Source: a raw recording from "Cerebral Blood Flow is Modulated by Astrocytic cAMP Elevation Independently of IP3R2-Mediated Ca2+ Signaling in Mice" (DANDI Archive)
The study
Astrocytes wrap the brain's blood vessels. The authors ask whether raising astrocyte cAMP changes vessel diameter, and whether this needs calcium release through IP3 receptor type 2 (IP3R2). bPAC, a bacterial enzyme that makes cAMP under blue light, is expressed in mouse cortical astrocytes by AAV. Control mice, IP3R2 knockouts, startle and whisker stimulation serve as comparisons.

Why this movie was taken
It is one of many recordings and may be uneventful. A male bPAC mouse, 11 weeks, under ketamine-xylazine, received a 3 s blue-light pulse at 18.9-21.9 s. The file lists an Itpr2 (IP3R2) mutant strain, but the caption does not state knockout, so genotype is unsure. Somatosensory cortex is seen from above by one-photon macroscope; albumin-mScarlet makes plasma bright. Left: fluorescence. Right: smoothed change from the first 18 s (mid-grey none, white +5%, black -5%). Bright lines along both walls mean widening, dark lines narrowing, one of each movement. 150 frames, 0.8 s apart, 0-119.2 s, each averaging 4 raw frames. Sideways shifts were corrected and broad brightness changes divided out; light leak can dim vessels during the pulse. Scale not recorded.

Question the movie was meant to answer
Does the diameter of any surface vessel change after the blue light and, if so, which vessels, in which direction and when?

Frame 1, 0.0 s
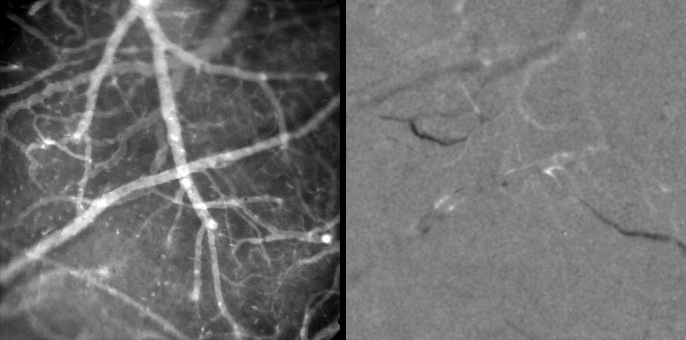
Mouse somatosensory cortex is fed by pial arteries, which run over the surface and send arterioles down into the tissue, and is drained by venules returning to it. Smooth muscle sets arterial calibre, while astrocyte endfeet wrap arterioles, capillaries and venules within the tissue and can release dilating or constricting signals. Here blue light will make bPAC raise cAMP in those astrocytes. If the vessels respond, the signal might depend on IP3R2 calcium release, though this animal's genotype is uncertain.

Albumin-mScarlet fills the plasma. The sharp, bright branching tree, with several branches ending abruptly as if diving, is probably arterial, as may be the long vessel crossing it; the broader, fainter trunks are probably veins.

The light is still 18.9 s away, yet the bed is not perfectly still. Short stretches of the long crossing vessel have paired bright walls, so they are slightly wider than their baseline average, and a darker patch lies nearby. This local, uneven pattern suggests spontaneous vasomotion. Two thin vessels are dark along single continuous lines, which could mean narrowing, but also less plasma and more red cells passing, or a shifted stream. Most other walls match baseline, so any evoked response must exceed this local variation.

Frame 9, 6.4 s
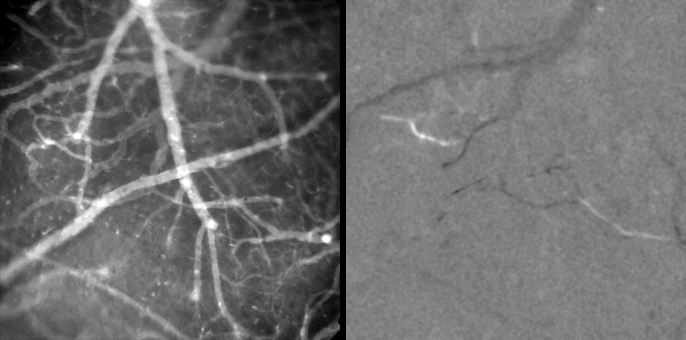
Blood of varying composition is moving through the venous side while arterial calibre shifts only slightly, all before the light. A stretch of the broad, faint trunk brightens at its tributary end by 2.4 s, brightens along most of its length at 3.2 s, and at 4.0 s remains bright mainly toward the wider trunk; a dark stretch follows by 5.6 s. That travel toward the larger vessel fits venous drainage. Because the whole lumen changes rather than its two walls, plasma-rich and then red-cell-rich blood is probably passing.

The two thin vessels that began dark are now bright along single lines, which favours changing plasma content over the narrowing considered earlier. A neighbouring small vessel meanwhile darkens, so these fluctuations are local.

The long crossing vessel's bright walls fade by about 3 s, and short dark wall segments remain, consistent with mild spontaneous vasomotion. The main arterial tree stays near baseline.

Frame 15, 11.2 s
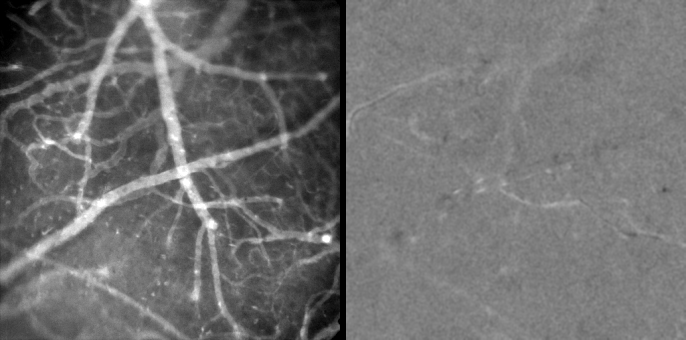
The venules are mixing blood of different plasma content where they join, with no sign of a coordinated diameter change; the light is still 7.7 s away. At 6.4 s, one thin vessel carried plasma-rich blood and its darker neighbour probably carried more red cells. By 8.0 s the bright signal has passed their junction into the shared continuation, while the other branch stays dark. Two inputs converging on one outlet fit venous drainage. By 8.8 s this signal has mostly gone, too brief and too mobile to be a calibre change.

The second bright venule fades more slowly, from about 9.6 s. A nearby small vessel, dark at 7.2 s, is bright by 11.2 s, and the dark broad trunk is now near baseline or slightly bright.

The long crossing vessel's short dark wall segments partly give way to bright ones, consistent with small vasomotion or slight residual movement. The main arterial tree remains near baseline.

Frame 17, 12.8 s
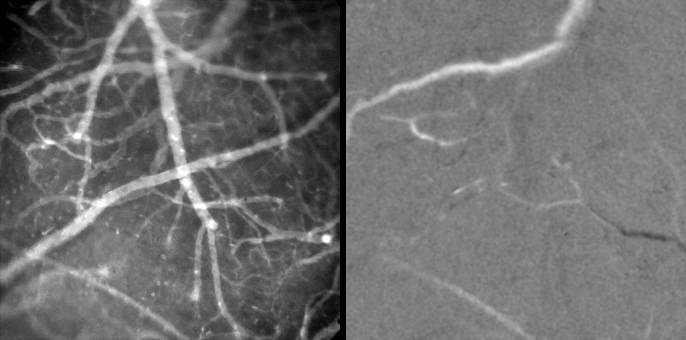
A second, stronger slug of plasma-rich blood, probably with fewer red cells, is draining through the broad, faint trunk, still 6.1 s before the light. The trunk carries only a weak trace at 11.2 s. By 12.0 s it is brightest at its tributary end and fades toward the wide end, and by 12.8 s the signal fills it through to the wide end. This repeats the direction seen at 2.4-4.0 s and supports calling it a vein. The whole lumen brightens rather than its two walls, so widening is unlikely.

A small looping vessel nearby and another probable vein also brighten, while the thin venules' shared outlet turns dark by 12.0 s. That dark stretch then clears beside the junction and extends downstream, as a red-cell-rich slug would. Opposite changes in separate vessels argue against one bed-wide signal; uneven capillary inflow may supply these slugs.

The long crossing vessel's short dark wall segments mostly fade by 12.8 s, and the main arterial tree stays near baseline.

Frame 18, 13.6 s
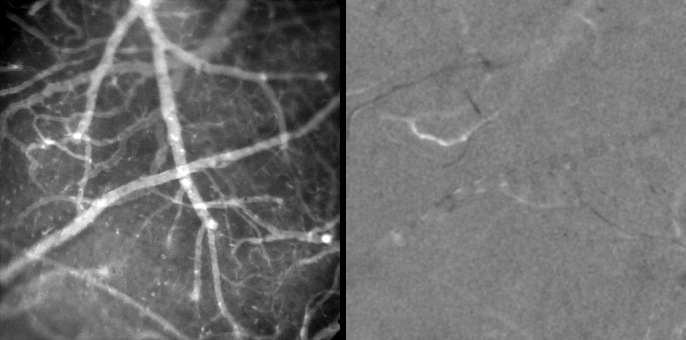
The plasma-rich slug has drained from the broad trunk within a single 0.8 s step, leaving its tributary end slightly darker than baseline and only a faint bright trace toward the wide end. That order again fits flow toward the larger vein, and so abrupt a clearance of the whole lumen favours passing blood over a widening that then reversed.

The small looping vessel drains more slowly: its plasma-rich blood has advanced past the bend and along the far limb. A darker side branch meets it there, and a thin dark edge runs beside the bright limb, so plasma-rich and red-cell-rich streams may be flowing side by side before they mix. The thin venules' outlet has meanwhile lost most of its dark slug, and the other bright probable vein has nearly cleared.

The long crossing vessel shows only short, mixed bright and dark wall segments, and the main arterial tree stays near baseline, 5.3 s before the light.

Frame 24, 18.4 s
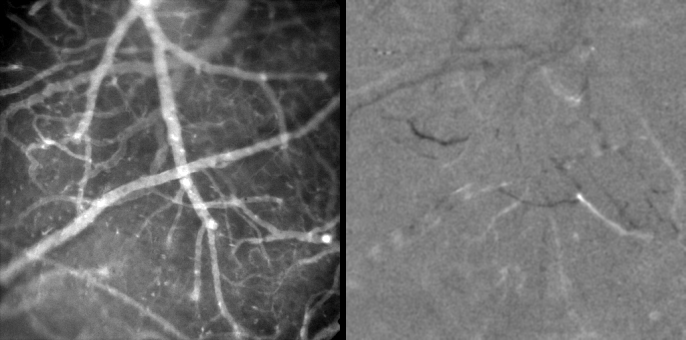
The venules are still carrying alternating plasma-rich and red-cell-rich blood, now with good evidence of laminar flow. At 14.4 s the looping vessel's plasma-rich slug has moved on and its side branch is bright into the shared outlet. From 15.2 to 17.6 s the loop is dark, and its dark stream runs beside the side branch's bright one past their junction, strengthening the earlier guess of unmixed streams. The broad trunk they drain toward stays dark, then partly clears by 18.4 s.

By 18.4 s the thin venules' outlet brightens within one step, starting sharply at the junction, while one input is dark. The slug probably passed between frames or entered from a deeper venule.

From 16.0 s the main arterial trunk and its lower branches brighten faintly together, by about half a percent, with no clear order that would show a flow direction. Without paired walls, slight plasma enrichment, focus drift or weak vasomotion all fit. This began before the light, so it is not a bPAC response, although the 18.4 s average may include the pulse's first moments.

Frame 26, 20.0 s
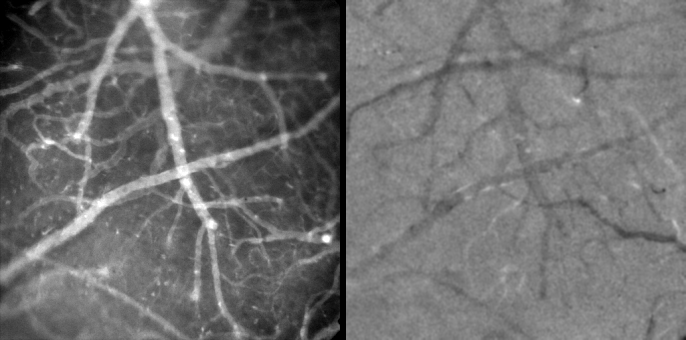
Blue light is now on, so bPAC should be making cAMP in the astrocytes, but the arteries give no clear sign of a diameter response in the first second. By 19.2 s the main arterial tree and much of the long crossing vessel dim across their whole width in one step, and they stay dim at 20.0 s. Narrowing should darken mainly the two walls, so light leak adding background is the likelier cause; a small calibre change could hide beneath it. The crossing vessel's short bright wall segments were there before the light. Any relay from cAMP to smooth muscle probably needs more time.

Venous drainage continues. The thin venules' plasma-rich slug moves down their outlet, fading upstream by 19.2 s, and by 20.0 s red-cell-rich blood probably fills it to the confluence, where a plasma-rich tributary joins. This stretch is much darker than the arteries, so leak alone cannot explain it.

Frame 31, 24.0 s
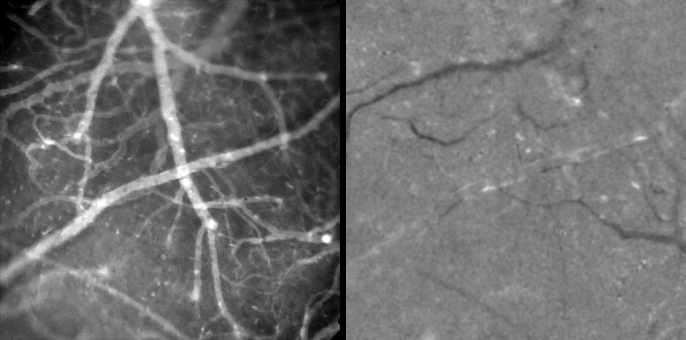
The arteries still show no clear evoked diameter change about 2 s after the pulse. The main arterial tree and long crossing vessel stay dim across their whole width at 20.8 s, partly recover at 21.6 s, and return near baseline by 22.4 s, just after the light ends. That match to the pulse strengthens the light-leak reading over narrowing that relaxed at once. The crossing vessel then shows short bright stretches, mostly along one wall. Averaged along its length it is about 1.6% wider than baseline, but this slow creep began at about 16 s, before the light, so it cannot yet be called a response; weak vasomotion or a small shift would fit. Any cAMP-driven signal to smooth muscle is either slower or too weak to separate from this.

Venous blood keeps changing composition. The plasma-rich tributary fills to the confluence at 20.8 s, clears from its upstream end by 21.6 s and is slightly dark by 24.0 s. Red-cell-rich blood probably darkens the broad trunk, reaching its wide end by 24.0 s, and a small curved venule from 21.6 s. Similar slugs preceded the light, so they are not evidence of a bPAC effect.

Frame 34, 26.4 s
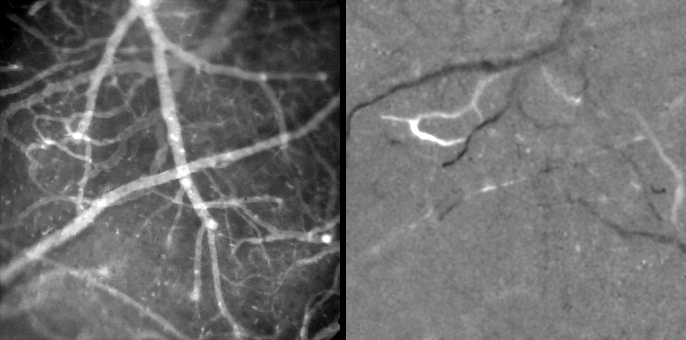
The arteries still show no coordinated diameter response about 4.5 s after the pulse, while the venules exchange blood of sharply different composition. The small curved venule clears its red-cell-rich blood from the upstream end by 24.8 s. A strong plasma-rich slug then fills its bend at 25.6 s and reaches a junction downstream by 26.4 s. There it meets a venule that has darkened since 24.8 s, and their shared outlet is still dark.

The same slug also travels along a second limb toward the wide end of the broad trunk, so one inflow seems to divide between two drainage routes, probably through an interconnected venous loop. Near the field's edge, another venule fills with plasma-rich blood toward its confluence.

These signals fill whole lumens and advance along them, so passing blood fits better than widening. Altered capillary inflow after the light is possible, but similar slugs came before it. The crossing vessel keeps only a short bright stretch, mostly along one wall.

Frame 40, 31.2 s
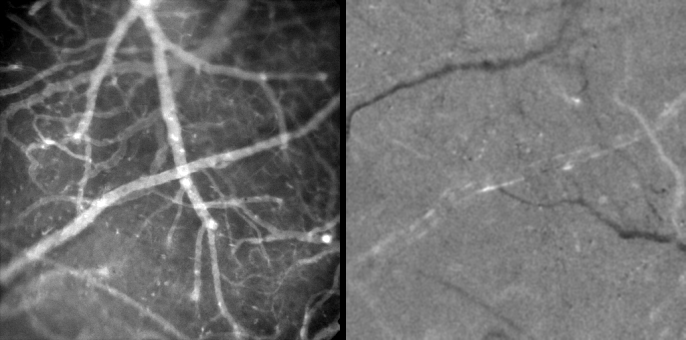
The long crossing vessel, probably an artery, now gives the first plausible sign of widening. Bright stretches spread along it from 28.0 s, about 9 s after light onset. By 31.2 s faint lines follow both walls on one side of its crossing with the main trunk, while on the other side one wall still dominates. Its mean width is only about 2% above baseline, little more than just after the pulse. A sideways shift would darken one wall along its length, and that is not seen. The delay fits a slow relay from astrocyte cAMP to smooth muscle, but this vessel also had paired bright walls before the light, so spontaneous vasomotion remains possible. The main arterial tree stays near baseline.

Venous transit continues. The curved venule's plasma-rich slug enters the shared outlet at 27.2 s alongside a darker stream, then mostly clears by 28.8 s. The edge venule that crosses the artery empties by 28.0 s and refills toward its confluence by 31.2 s. The broad trunk, a long faint vein, stays dark throughout, as it has for most of the time since about 14 s. Sustained red-cell-rich inflow is likely, and because it began before the light it is not a bPAC effect; two plasma-rich slugs in the baseline also make it look darker.

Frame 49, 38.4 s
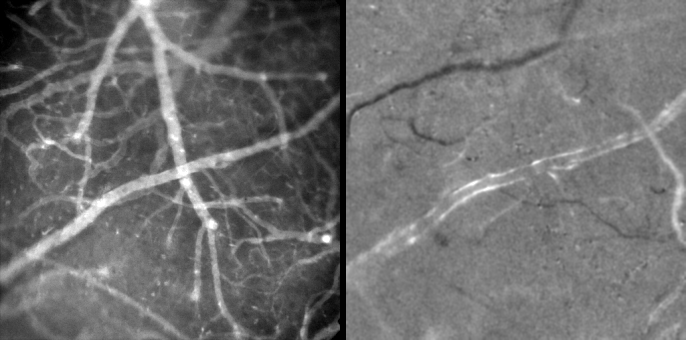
The long crossing vessel is now clearly widening, so its smooth muscle is probably relaxing. Its mean width climbs steeply from 32.0 s, from under 3% above baseline to about 4% by 32.8 s and 6% by 38.4 s, some 16 s after the pulse. The rise is nearly simultaneous along the whole vessel and brightest beside its crossing with the main trunk. A short side branch near the crossing brightens, and from about 33 s so does a separate thin vessel near the field's edge, which broadens along its length and is probably a second arteriole. This is stronger and more sustained than the paired walls seen before the light, which makes ordinary vasomotion less likely, though one trial cannot exclude a slow spontaneous dilation. A relay from astrocyte cAMP could explain the delay; IP3R2's role remains untested here. The main arterial tree keeps its width, so either these arteries do not respond or the tree is not arterial.

In the curved venule, plasma-rich blood fills the lumen at 33.6 s and is gone by 35.2 s. Red-cell-rich blood then spreads from the bend toward the junction between 36.0 and 36.8 s. That whole-lumen reversal is passing blood, unlike the artery's lasting wall signal.

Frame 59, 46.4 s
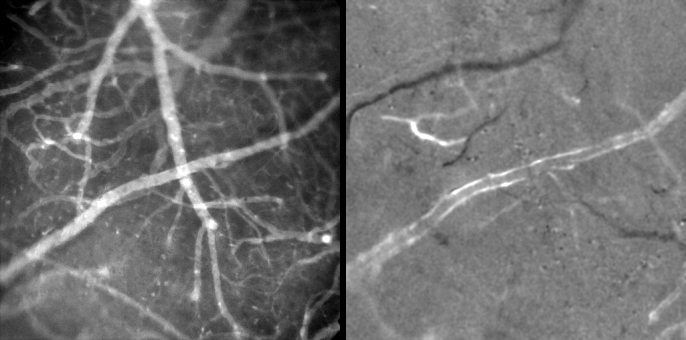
The long crossing artery reaches its widest, about 7.5% above baseline, roughly 24 s after the pulse, so its smooth muscle is probably still relaxed. Width has crept up from about 6.6% at 39.2 s. Both walls stay brightly paired beside the main trunk through 46.4 s, the far end stays brighter than baseline, and the short side branch stays bright. The thin vessel near the field's edge also stays broadened, by about 10%. The main arterial tree, crossed by the widened artery, keeps its width, which argues against a general focus change. In other work bPAC activity decayed after light with a time constant of about 10 s [PMC8522238], so lingering cAMP or slow downstream signalling could sustain this, as could slow spontaneous dilation.

The curved venule carries red-cell-rich blood until 44.0 s. Plasma-rich blood then appears faintly in its thin tributaries at 44.8 s and by 46.4 s fills the bend to the junction, where the other venule and shared outlet are still dark. This repeats the slug at 25.6-26.4 s. The plasma-rich vein crossing the artery empties by 40.0 s, refills by 44.0 s and clears again from upstream, while the long faint vein stays dark.

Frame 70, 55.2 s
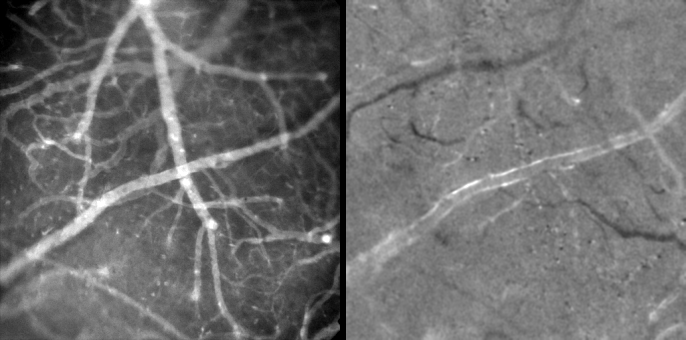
The long crossing artery still holds its dilation about 33 s after the pulse, so its smooth muscle has not regained its baseline tone. Both walls stay brightly paired beside the main trunk, perhaps slightly weaker by 55.2 s, which may be the start of recovery. Its wall signal persists while plasma-rich slugs come and go in the venules, so passing blood does not explain it. The main arterial tree stays near baseline. Slowly decaying cAMP signalling or a spontaneous slow dilation could both produce this plateau.

The curved venule's plasma-rich blood spreads toward the broad trunk by 48.0 s and also runs beside the dark stream in the shared outlet, again without mixing. It fades, is gone by 53.6 s, and red-cell-rich blood follows by 55.2 s, just as the other venule and outlet turn faintly bright, so the two inputs have swapped. The vein crossing the artery passes repeated slugs, filling at 48.0 and 51.2 s and clearing from upstream, while the long faint vein's dark signal weakens.

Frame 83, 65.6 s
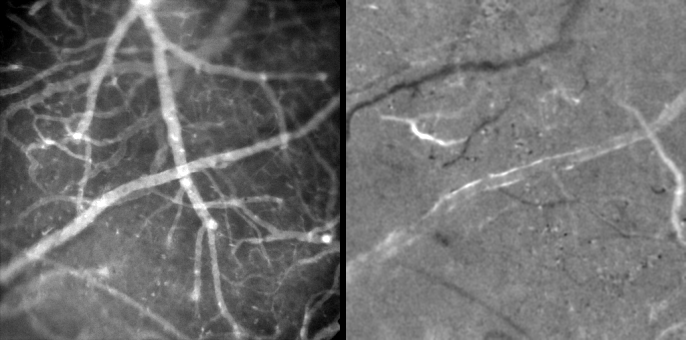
The long crossing artery is beginning to regain tone about 44 s after the pulse. Its width stays near 6% above baseline through 64.0 s, then slips to about 5% at 64.8-65.6 s, as the paired walls become weaker and more broken and the short side branch drops close to baseline. Both walls lose signal together, so a sideways shift is unlikely; smooth muscle is probably starting to recontract, though most of the dilation remains. Decaying cAMP signalling or the end of a spontaneous dilation would both fit. The main arterial tree stays near baseline.

The curved venule stays dark with red-cell-rich blood until 64.0 s, then fills abruptly to the junction with plasma-rich blood by 65.6 s, as the other venule and outlet turn dark. Earlier fillings near 6, 13, 26, 33 and 46 s came at uneven intervals, so capillary inflow switches irregularly rather than on a fixed rhythm. The vein crossing the artery also refills with plasma-rich blood. The long faint vein is dark again along its length, so its earlier weakening was not a lasting recovery.

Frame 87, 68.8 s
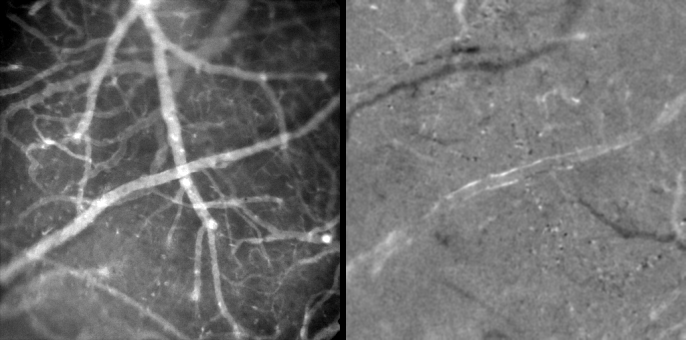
The long crossing artery is recontracting fairly quickly about 47 s after the pulse. Its mean width falls from about 5% above baseline at 65.6 s to just over 3% at 68.8 s, although both walls remain paired beside the main trunk, so smooth muscle has regained more than half of the lost tone since the peak. The main arterial tree stays near baseline.

The venous inputs change faster still. The curved venule's plasma-rich slug passes into the shared outlet at 66.4 s, as the other venule's darkness lifts, and is gone by 67.2 s. Red-cell-rich blood then briefly darkens the bend at 68.0 s. This filling was much shorter than the one beginning at 46 s.

The vein crossing the artery clears from upstream by 67.2 s, while a thin tributary near its downstream end darkens through 68.8 s, probably with red-cell-rich blood. Beside the still-dark long faint vein, a neighbouring small vessel abruptly shows separate dark and bright stretches at 68.8 s, more like mixed blood than a calibre change.

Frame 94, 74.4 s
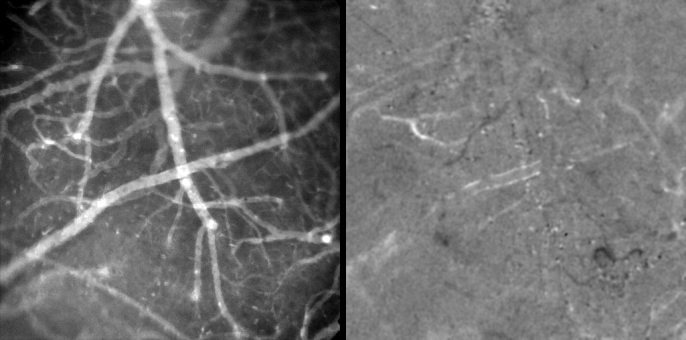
The long crossing artery is still regaining tone, now slowly, about 52 s after the pulse, so its smooth muscle is probably recontracting. Its mean width slips from just over 3% to just under 3% above baseline. Its paired bright walls shorten and dim from about 72 s, and by 74.4 s they are clear mainly beside the main trunk, with the stretches on either side fainter. The opposite wall is now the stronger of the pair, so a slight shift may add to the last step. The main arterial tree stays near baseline. Fading cAMP signalling or the end of a spontaneous dilation still both fit.

The curved venule fills with plasma-rich blood at 69.6-70.4 s, clears by 72.8 s and fills again at 74.4 s, as the other venule darkens. A separate fine loop near the lower branches, probably a capillary, loses its plasma signal abruptly at 72.8-73.6 s, and a fine vessel joined to it darkens too. Red cells have probably packed into it, either passing slowly or stalled. The long faint vein weakens in steps and is near baseline by 74.4 s, so its red-cell-rich inflow is probably easing.

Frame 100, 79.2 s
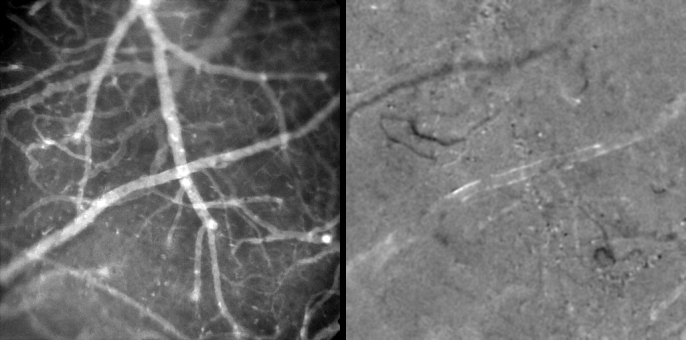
The long crossing artery stops regaining tone and probably relaxes slightly again, about 57 s after the pulse. Its mean width edges up from under 3% to about 3.5% above baseline. Paired wall signals shorten their gap from about 76.8 s and extend on both sides of the main trunk by 79.2 s, although the stretch right beside it is no stronger. Tone is fluctuating along the vessel, as vasomotion on top of a slow dilation would do. The stronger wall on one stretch may include slight movement. The main arterial tree stays near baseline.

The curved venule's plasma-rich slug reaches the junction by 76.0 s and is gone by 76.8 s. Red-cell-rich blood replaces it from 77.6 s, also along the second limb, and runs beside the other venule's now plasma-rich stream in the outlet. The two inputs have swapped again.

The fine vessel joined to the dark capillary loop darkens most at 75.2 s and then clears, but the loop stays dark, which favours a local stall over passing red cells.

The long faint vein darkens from its far end at 75.2 s and along its length by 76.0 s, so its red-cell-rich inflow had only paused. The vein crossing the artery clears from upstream.

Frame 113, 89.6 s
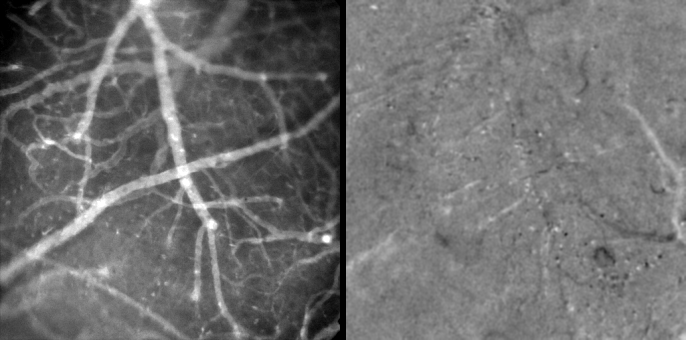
The long crossing artery has regained most of its tone by about 68 s after the pulse, so its smooth muscle has probably recontracted. It stays about 3.5-4% wider than baseline until 84.8 s, then loses nearly all of this within 5 s and is under 1% wider by 89.6 s, when only short traces of paired wall remain and the brightened far end is near baseline. The thin arteriole near the field's edge loses most of its widening over the same seconds, so both vessels recontract together. A short dark line beside the main trunk at 89.6 s could be slight local narrowing, but streaks along other vessels suggest some movement in that last step. Waning cAMP signalling or the end of a spontaneous dilation still both fit, and the main arterial tree shows no matching change.

The curved venule clears by 82.4 s, refills with red-cell-rich blood by 84.8 s, then clears from upstream. Plasma-rich blood reaches the junction at 88.0 s and leaves only a faint trace in the outlet by 89.6 s, while the fine capillary loop stays dark. The vein crossing the artery fills at 82.4 s, empties and refills, and the long faint vein finally nears baseline.

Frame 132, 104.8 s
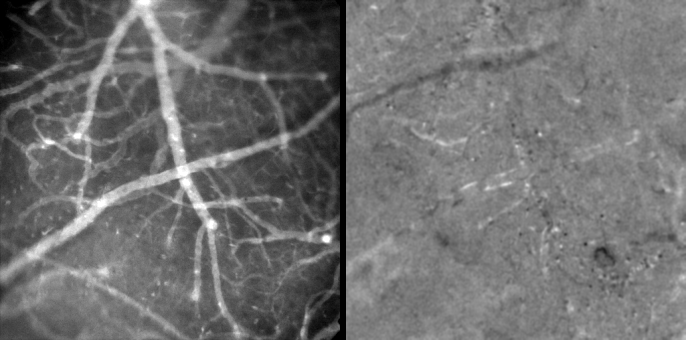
The long crossing artery dilates again, weakly and in patches, about 78-83 s after the pulse. Short bright stretches come and go beside the main trunk from 92.0 s. By 100.0 s both walls brighten on one side of the crossing, and the far end brightens too. The paired walls remain at 104.8 s, although one wall dominates at 102.4 s, so slight movement may contribute. With no new light, spontaneous vasomotion is the likelier cause, though lingering signalling cannot be excluded. The mean widening is only 1-2%, so fluctuation of this size is not enough to explain the earlier rise above 7%. The main arterial tree stays near baseline.

The curved venule carries red-cell-rich blood at 92.0 s, turns slightly plasma-rich at 96.8 s, darkens again by 98.4-100.0 s and holds plasma-rich blood at 104.0-104.8 s. The long faint vein is dark again by 92.0 s, but a plasma-rich slug enters it at 98.4 s and fills it at 99.2 s before it darkens once more, so its dark state is interrupted by passing blood. The vein crossing the artery drains its plasma-rich blood from upstream, while its thin tributary darkens most near 98 s, then clears from upstream.

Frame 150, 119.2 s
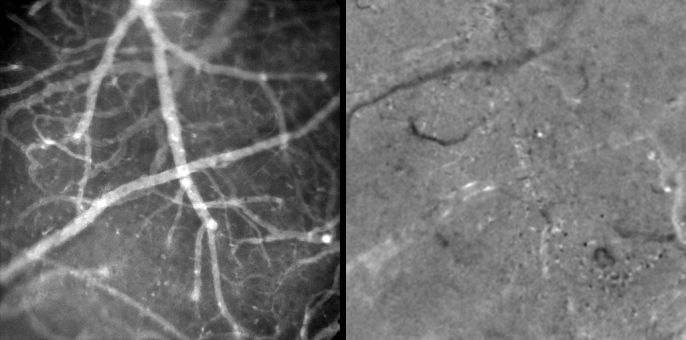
The long crossing artery ends the recording with small, shifting patches of dilation, so its smooth muscle tone is still fluctuating by 1-2% about 97 s after the pulse. Paired bright walls beside the main trunk persist at 107.2 s, fade by 112.0 s as the far end also dims, then reappear from 114.4 s on a neighbouring stretch, where one wall dominates at 119.2 s and slight movement may add. Such wandering patches fit vasomotion. The main arterial tree never shows a matching change. The clearest diameter response therefore remains this artery's slow widening from about 28-32 s until nearly 90 s, shared by a thin arteriole near the field's edge; cAMP is a plausible cause, but one trial cannot separate it from spontaneous dilation or test IP3R2.

Venous blood keeps changing composition. The curved venule turns red-cell-rich by 107.2 s, clears by 109.6 s and darkens again at 114.4 s, while the long faint vein clears at 109.6 s, then darkens again. Plasma-rich blood fills the edge venule that crosses the artery from 112.8 s and begins to clear from upstream by 119.2 s. The fine capillary loop is still dark after some 46 s; in other work most stalls in cortical capillaries lasted under 8 s [PMC10495839], so if flow has stopped this is a long one.

